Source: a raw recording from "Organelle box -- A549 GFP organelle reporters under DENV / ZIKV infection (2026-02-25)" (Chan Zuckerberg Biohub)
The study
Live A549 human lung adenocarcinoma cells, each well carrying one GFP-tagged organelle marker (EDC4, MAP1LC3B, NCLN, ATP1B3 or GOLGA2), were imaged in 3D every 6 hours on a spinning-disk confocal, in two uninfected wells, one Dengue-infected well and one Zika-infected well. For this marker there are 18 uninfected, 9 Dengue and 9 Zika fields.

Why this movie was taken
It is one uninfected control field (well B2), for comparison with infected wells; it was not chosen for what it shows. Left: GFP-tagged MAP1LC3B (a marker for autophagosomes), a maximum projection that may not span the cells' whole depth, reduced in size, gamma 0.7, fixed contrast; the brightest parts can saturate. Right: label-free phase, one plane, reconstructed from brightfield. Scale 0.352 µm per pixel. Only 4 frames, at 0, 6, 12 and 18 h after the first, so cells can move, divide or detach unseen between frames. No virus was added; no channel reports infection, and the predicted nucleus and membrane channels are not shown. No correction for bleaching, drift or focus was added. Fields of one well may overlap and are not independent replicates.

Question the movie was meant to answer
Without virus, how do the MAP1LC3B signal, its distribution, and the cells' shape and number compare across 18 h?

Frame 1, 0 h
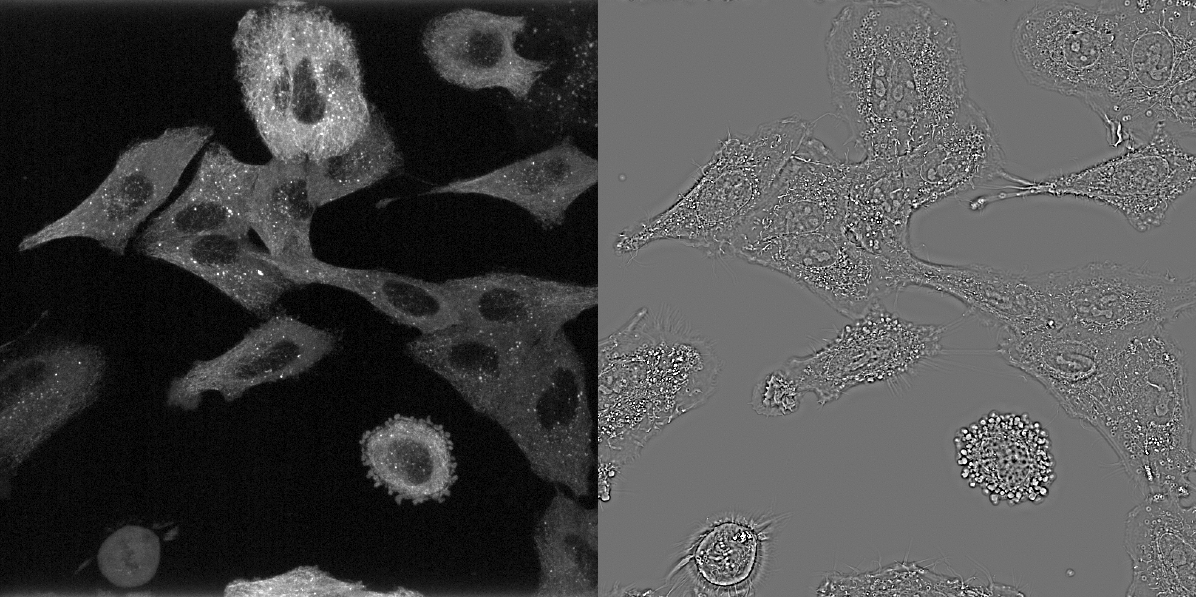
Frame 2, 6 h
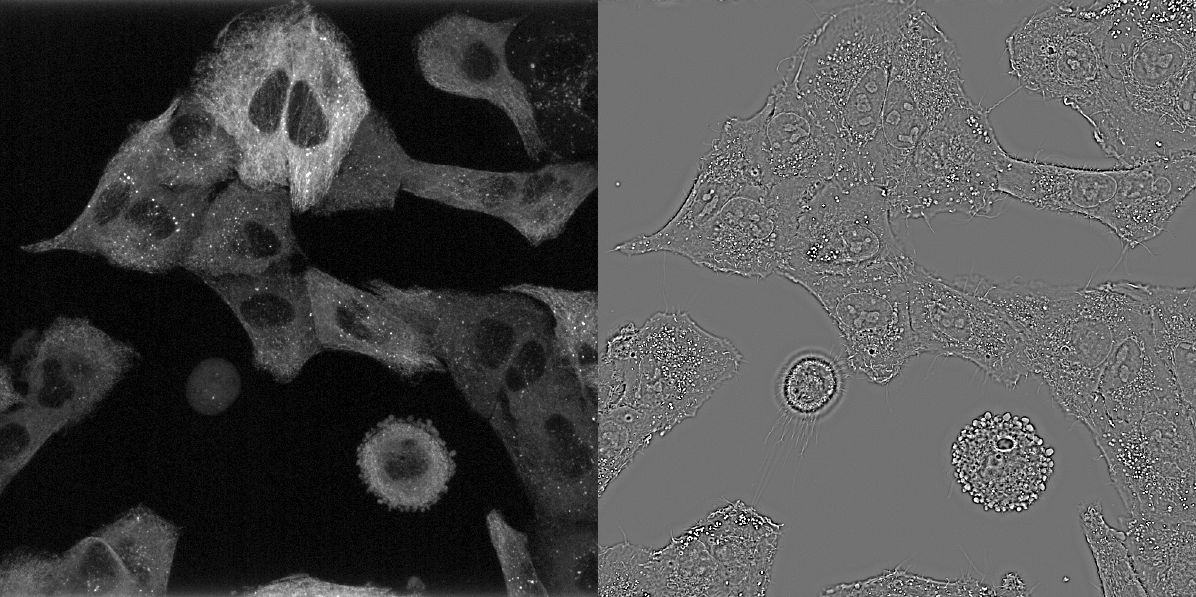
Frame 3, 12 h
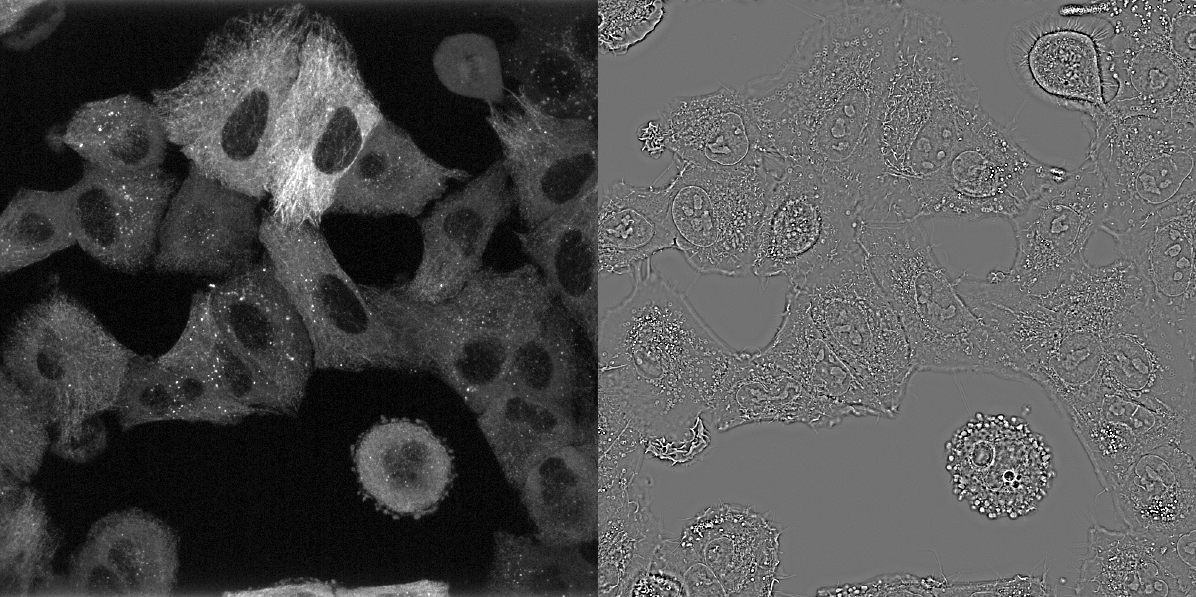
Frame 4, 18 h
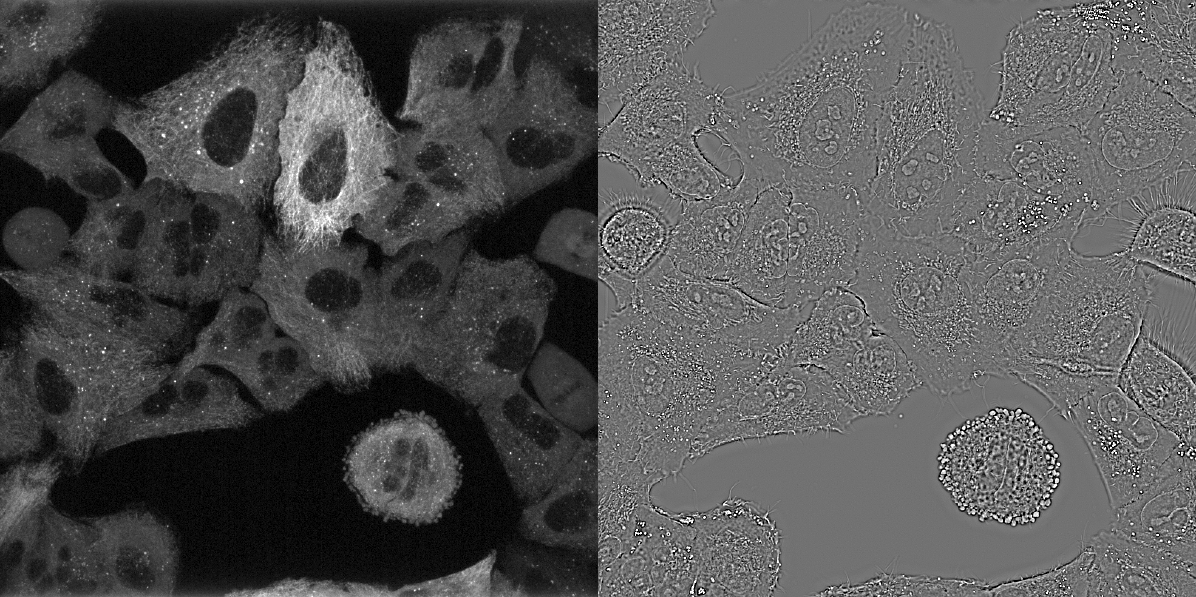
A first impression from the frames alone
Persistently blebbing, unspread cell enlarges for 18 h, keeps its LC3B and ends with a split LC3B-poor centre. Seen: the cell stays in place, remains covered in blebs in every frame, has a larger footprint at each time point (earlier measurement: about 880 to 1,350 µm²) and does not lose GFP-LC3B. At 18 h, elongated LC3B-poor zones lie beside a narrow LC3B ridge where earlier frames showed one central nuclear zone. Established: apoptotic cells usually shrink and fragment, and lysed cells lose soluble GFP. Inference: this is a living cell that cannot spread. It may have gone through nuclear division without separating, made two daughters that stayed apposed, or folded its nucleus. Slow swelling before death (oncosis) or flattening of a tall cell would also enlarge the footprint without growth.

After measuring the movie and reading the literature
Blebbing cell flattens, ends with split dark centre
One uninfected lung cancer cell was covered in bubbles at all four six-hourly looks, covered about half as much area again by the end without a lasting loss of fluorescence, and finished with a bright line through its dark centre, which could be two nuclei, one folded nucleus or overlying cytoplasm.

First, what could not be tested: there is no death dye, DNA marker, membrane marker or volume, and nothing is seen between frames. Neither viability nor division is shown here.

What is seen is one cell in one uninfected field. It sits apart from its neighbours, carries blebs around its edge in 4 of 4 frames and shifts about 4 µm. Its footprint rises 54% by GFP and 48% by phase, at three GFP thresholds. Mean GFP dips 17% at 6 h and is 96% of its start at 18 h, while the field's mean falls. Contrast or thresholding is therefore unlikely to have made the enlargement. Flattening of a tall cell would produce it without growth.

The best reading is a living, poorly spread cell that slowly flattens, about 85%. Blebs can store spare surface and spontaneous non-apoptotic blebbing is known in other cultured cells. A blebbed cell in a Dengue field appears spread 6 h later. Slow swelling before death remains possible.

The split centre is a real image feature. A line search not drawn on any frame gives 9.7, 8.6 and 10.6 grey in the first three frames and 30.4 at 18 h, with a phase line along the ridge. But it is not unusual: among automatically found LC3-poor zones in six movies, 33 of 212 have a ridge of at least 20 grey and 93 of 212 pass a relative contrast of 0.3. Those zones were not checked singly. Thresholding still gives one connected dark region at 18 h, its share of the footprint does not rise, and the ridge is indistinct in the upper cytoplasm. Two apposed nuclear bodies and one folded nucleus are equally likely, about 40% each. Overlying cytoplasm in the projection is the rest.

At 6 and 12 h, three sharp-rimmed bodies lie over the centre, two clearly LC3-poor, and none is evident at 18 h. LC3-poor areas are thus not always nucleus. Whether these are vacuoles or engulfed material is unknown.

The whole pattern was seen in 0 of 5 other movies. The nearest, a blebbing two-compartment body in a Zika field, lost 55% of its mean GFP. It comes from an infected well and is not a matched replicate.

The record has no paper and mentions none of this. Failed abscission with poor adhesion is known. What remains as new is one more A549 example, with its nucleus unresolved. The archive's nucleus channel at 18 h, itself a prediction, is the quickest check.

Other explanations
1. One folded or lobed nucleus in a flattening cell, about 40%. For: lobed LC3-poor nuclei are common, similar ridges in 33 of 212 zones, LC3-poor area stays in proportion to footprint, no unseen division needed. Against: no such ridge in the 3 earlier frames. 2. Overlying cytoplasm or vacuole-like bodies, about 20%. For: the GFP is a projection and LC3-poor bodies came and went at 6 and 12 h. Against: no sharp rim at 18 h. 3. Oncosis or slow dying, about 12%: enlargement, blebs and vacuole-like bodies fit; GFP retention is against but does not exclude a stage before lysis. 4. Apoptosis, about 3%: no shrinkage or fragmentation. 5. Contrast, focus or threshold causing the enlargement, under 5%: three GFP thresholds and phase agree, field mean falls. 6. Flattening or real volume increase: not separable without stacks. Probabilities for the split (two bodies, 1, 2) and for viability (living, 3, 4) are separate.

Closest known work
Nearest: PMC10778383 (opened at passages) reports spontaneously blebbing HT1080 and fibroblast cells and blebbing as cells re-spread after mitosis, called non-apoptotic. Left as new: only one A549 example with 18 h of sparse follow-up. PMC3741384 (opened at passages): detached cells with blocked abscission form doublets and some become binucleate on re-attachment; same proposed outcome, but mouse GD25 cells in suspension with DNA-synthesis and cytokinesis tests. PMC4571092 (opened at passages): less adhesion or a soft substrate raises binucleation in fibroblasts. PMC5438690 (opened at passages): cytokinesis failure in spheroids. PMC11542918 (opened at passages): suspended MCF10A cells with disrupted actin form a reversible giant vacuole and resist anoikis; here bodies are smaller, the cell is on a substrate and actin was not disrupted. PMC10753850 (opened at passages): commentary on blebs and anoikis resistance in melanoma. PMC4807848 (opened at passages): rounded CHO cells store excess surface in bleb-like protrusions.

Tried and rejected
Corrected from my first version: I had said the ZIKV_1 body keeps its GFP; my own measurement shows a 55% fall, so it is not a repeat of the whole pattern. I had also called the main cell's GFP almost unchanged (it dips 17% at 6 h) and its interior smooth (not measured). Mean x area as content: rejected, maximum projection. Threshold count of LC3-poor parts: one main region in 4 of 4 frames, does not show the split. Trace-shaped ridge search: biased to frame 4, replaced by a check. Edge-to-edge boundary: ZIKV_1 positive control is also patchy, so its absence decides nothing. Area of one other rounded cell merged with neighbours, not used.

